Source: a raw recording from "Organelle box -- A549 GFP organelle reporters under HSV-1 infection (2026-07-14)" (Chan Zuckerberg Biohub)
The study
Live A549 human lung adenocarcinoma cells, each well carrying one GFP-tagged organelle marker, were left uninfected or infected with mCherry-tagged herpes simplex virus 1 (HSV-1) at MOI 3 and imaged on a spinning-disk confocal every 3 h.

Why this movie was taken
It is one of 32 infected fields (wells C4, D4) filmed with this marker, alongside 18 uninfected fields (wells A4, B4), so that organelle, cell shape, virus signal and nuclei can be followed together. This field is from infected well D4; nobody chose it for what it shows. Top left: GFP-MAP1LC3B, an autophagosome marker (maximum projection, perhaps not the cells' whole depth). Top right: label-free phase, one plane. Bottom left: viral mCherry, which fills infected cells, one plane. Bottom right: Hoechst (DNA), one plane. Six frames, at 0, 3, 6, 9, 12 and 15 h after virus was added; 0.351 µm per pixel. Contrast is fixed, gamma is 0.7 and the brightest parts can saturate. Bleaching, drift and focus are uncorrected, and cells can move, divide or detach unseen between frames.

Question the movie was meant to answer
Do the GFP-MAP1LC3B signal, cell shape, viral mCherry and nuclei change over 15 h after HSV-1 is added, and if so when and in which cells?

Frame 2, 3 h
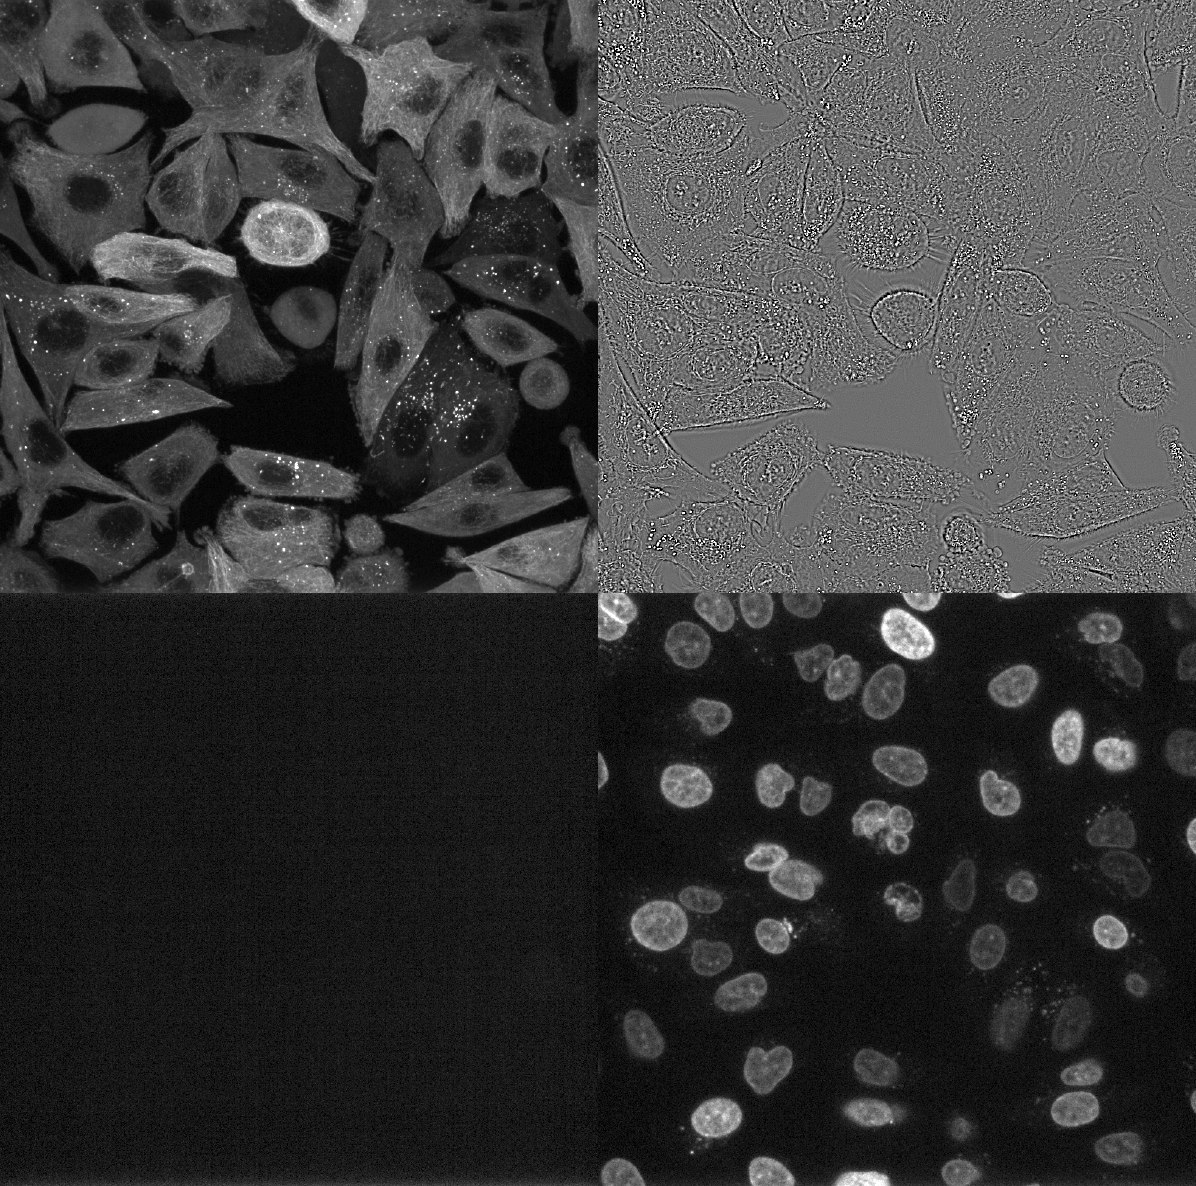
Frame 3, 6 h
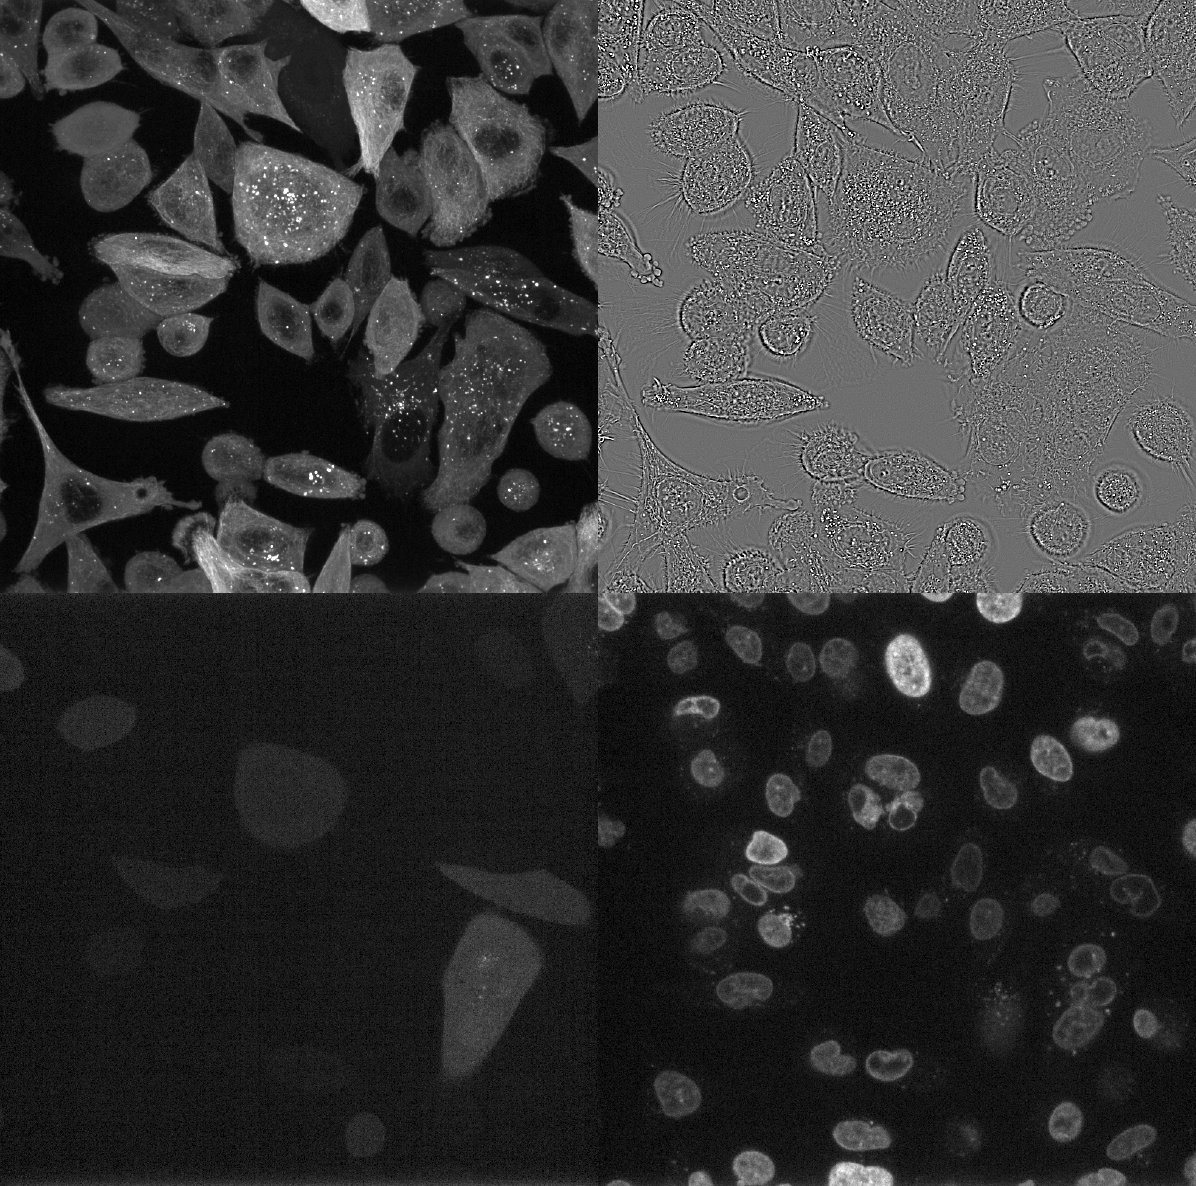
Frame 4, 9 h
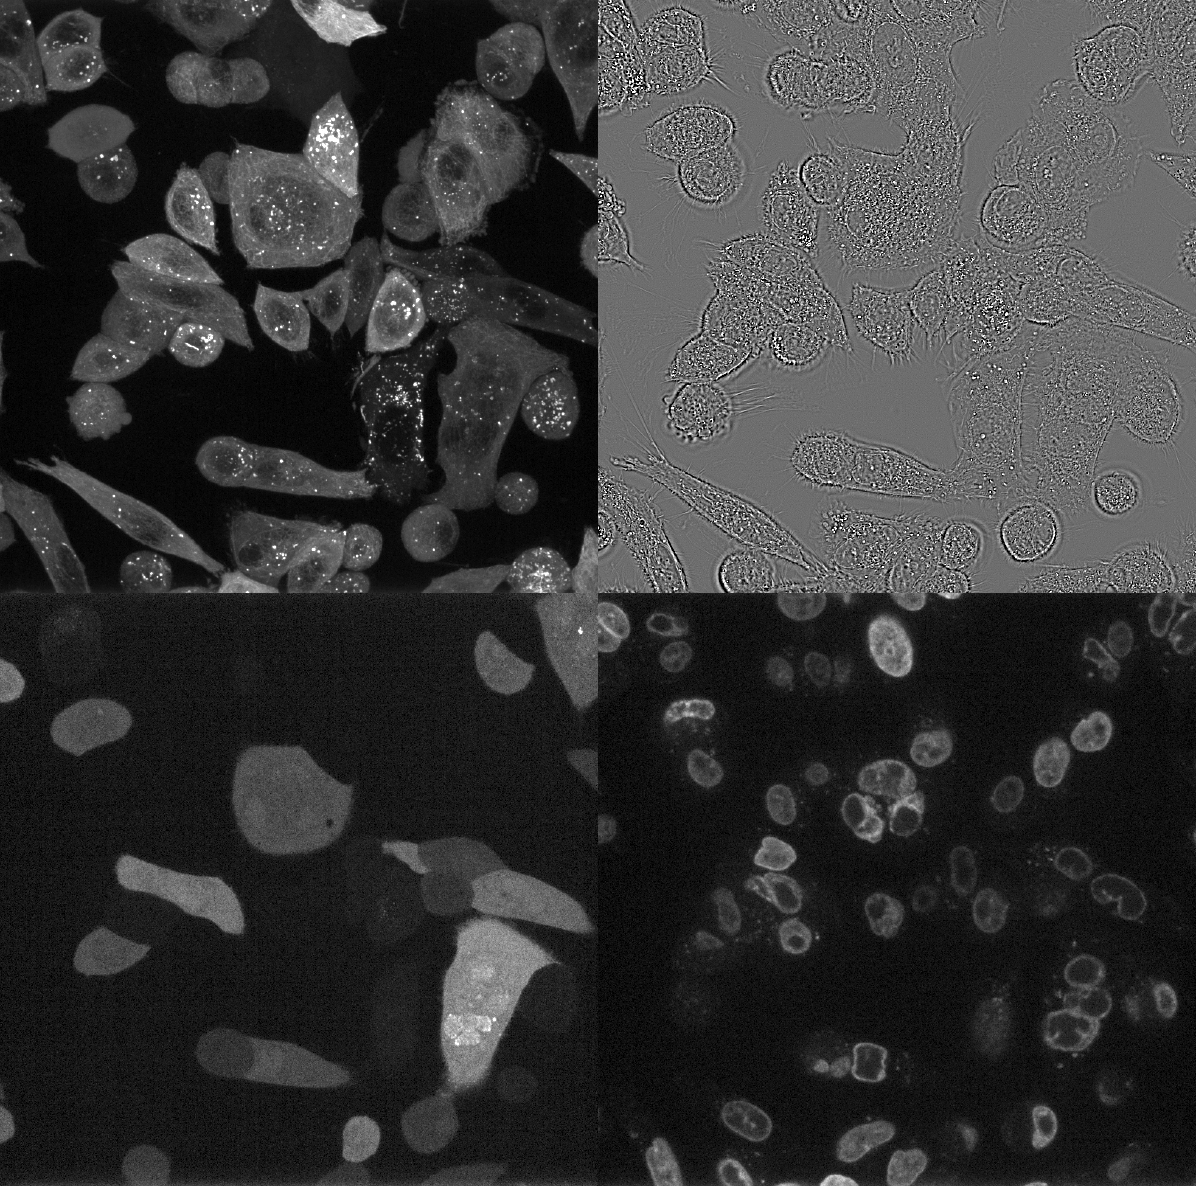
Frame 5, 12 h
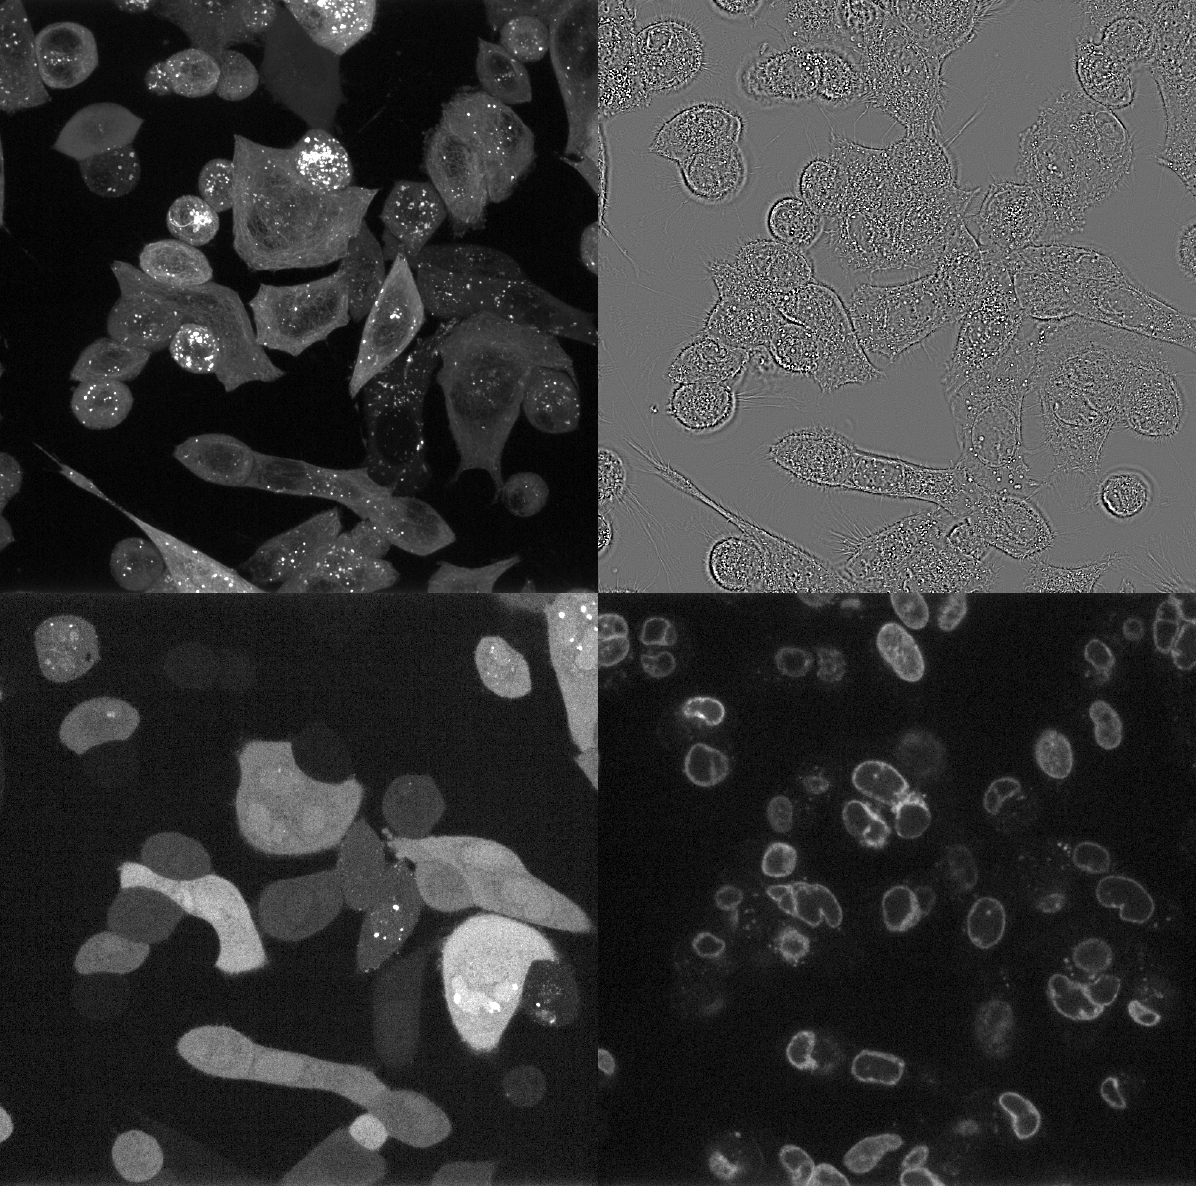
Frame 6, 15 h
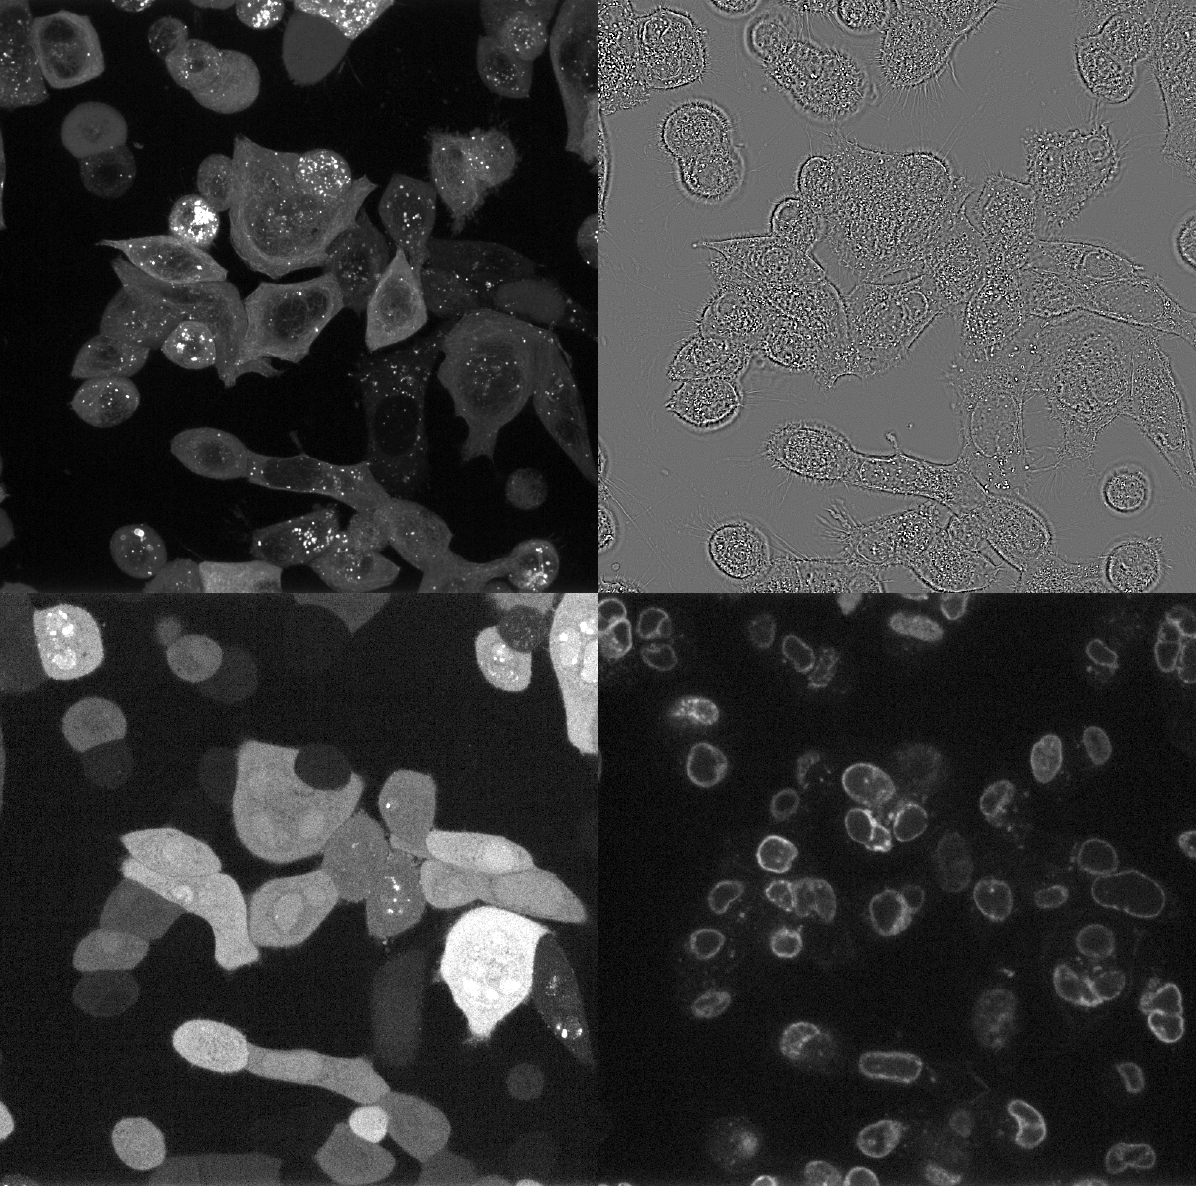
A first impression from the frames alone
Discrete mCherry foci appear in cells whose diffuse viral reporter is still weak, including an LC3B-puncta-rich cell beside the brightest fused body. Seen: at 12 and 15 h the cell abutting the brightest fused body stays near background in diffuse mCherry but contains several sharp mCherry dots, and the same cell is rich in GFP-LC3B puncta from about 9 h. A second weakly positive cell has brighter foci at 12-15 h, perhaps faintly at 9 h. The background says mCherry fills infected cells, so foci without a matching diffuse pool are unexplained. Known: mCherry resists acid and proteolysis and can accumulate in lysosomes. Inference: these cells may be taking up viral protein or debris from bright neighbours, or delivering their own viral protein to autolysosomes. Early viral assemblies or autofluorescent lysosomes are alternatives. The planes differ (GFP maximum projection, mCherry one plane), so colocalisation cannot be claimed.

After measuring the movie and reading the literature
Bright viral dots mostly overlie infected cells' nuclei
Sharp red dots in some herpes-infected cells are real and seen only with virus; in 36 of 47 groups of bright dots at least half overlie a nucleus, and dots meet the autophagy marker no more than chance, so clumped viral protein fits better than swallowed debris, though what the dots are was not tested.

What cannot be tested comes first. There are no mCherry or Hoechst z-stacks, no capsid or lysosome stain and no named virus construct, so what the dots contain, and why they form, is untested.

The dots themselves are real. The two named cells have 4 and 7 bright dots at 12 h and 5 and 7 at 15 h. Similar dots occur in all three other infected fields opened and in none of 14 frames from two uninfected fields, under the same detector. mCherry is one plane, so projection did not make them. Saturation probably hides some in the brightest cells.

Two parts of the description need changing. The cells are not near background: diffuse mCherry rises to about four and nine times the field level by 15 h, and Hoechst moves into a rim. They look like infected cells with late onset, not bystanders. And dots are not specific to weak cells; they occur across the middle range of diffuse signal.

Position argues against lysosomes. In both cells most bright dots lie in the nuclear mask, though two of cell A's five at 15 h sit in haze beside the clear ring. Across four infected movies, 36 of 47 linked groups of bright dots are at least half nuclear, with mean nuclear fraction 0.72 against 0.44 for nearby random points; this survives eroding the nuclei and leaving out the main movie. Several results pull the other way: 10 groups have no nuclear dot, last-frame clusters are weakly enriched (0.64 vs 0.46, p=0.04, bright) or not at all when faint dots are included (p=0.61), and faint dots alone show no preference.

LC3 gives little support. Bright groups touch LC3 less often than chance (0.18 vs 0.26), although single dots in both cells do overlap it and cytoplasmic dots lean towards it without significance (0.41 vs 0.27, p=0.10). A modest true overlap could be missed: simulated power was 68% for one quarter of dots. GFP is also lost in acid.

The best reading, at about 70%, is viral mCherry product gathering in the nuclei of some infected cells. The nearest paper opened, PMC3432071, describes nuclear aggregates with cytoplasmic dots for fluorescent VP26 viruses. The even diffuse signal here fits a pure capsid fusion poorly, so aggregate, assembly site and quality-control domain (PMC2752995) stay open. What is left as new is small: this pattern in one live A549 data set, without LC3 enrichment. The original uptake or autolysosome explanation is not supported for the bright dots and remains possible for a minority of dim cytoplasmic ones.

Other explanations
1. Uptake from bright neighbours, about 7% for bright foci. For: A and some similar dim cells touch bright ones. Against: mostly nuclear position; A and B are themselves infected. Source of the material was not tracked, so this is not directly tested.
2. Own viral protein in autolysosomes, about 13%. For: individual overlaps in A and B, including a cluster at 12 h; cytoplasmic foci groups 0.41 vs 0.27 on LC3, p=0.10, n=54. Against: bright groups overlap LC3 less than chance; puncta area with and without nuclear foci 0.070 vs 0.054, p=0.49. The overlap test would detect half of foci truly on puncta in 100% of simulations but a quarter in only 68%, and acid can quench GFP, so mature lysosomes are not excluded.
3. Autofluorescence or camera artefact, under 2%: none in 14 uninfected frames, nor at 0-3 h in infected fields.
4. Bright neighbour's overlapping edge, under 3%: foci are separate from it.
5. Replication compartments or chaperone-rich domains holding the reporter: part of the best explanation, not separable here. The remaining few percent is unassigned.

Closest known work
PMC3432071 (opened) is nearest: fluorescent VP26 HSV-1 forms nuclear aggregates with cytoplasmic dots, depending on tag, cell type and time; wild type shows nuclear aggregates in a few cells by 12 h. Same: bright nuclear clumps in a subset of infected cells with small cytoplasmic specks. Differs: Vero and other cells, fixed, known VP26 constructs; here live A549, unnamed and mostly diffuse mCherry. Left as new: only that such foci appear in this reporter and cell line, without LC3 enrichment.
PMC2752995 (opened at selected passages): nuclear protein quality-control foci in HSV-1 infection; involves Hsc70, not a viral mCherry.
PMC2913958 (abstract only): VP26 mutation with nuclear capsid aggregation.
PMC12294389 (abstract only): GFP-LC3 shows no nuclear LC3 in HSV-1 infection.
PMC6832731 (abstract only): chromatin margination in HSV-1.

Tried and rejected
A loose focus detector marked cell edges and was replaced by a ring-contrast test. A check gave no output; rewritten as a check. Hoechst-spot overlap (37% vs 25%) is inflated by the nuclear rim; outside nuclei it was at chance (0.06 vs 0.06). An 81% vs 48% focus-frame figure counts foci repeatedly and was replaced by linked groups. Linking is by position, so a cell may be split or two merged; groups are not exact cells. Choosing each group's richest frame favours strong examples, which may explain why it exceeds the last-frame result. Processing: gamma was inverted; display saturation hides foci in the brightest cells; downsizing blurs but cannot create isolated dots absent from controls. The GFP projection can create chance LC3 overlap and does not affect the mCherry dots, which are one plane. Coarse best channel shifts were 0-4 px.

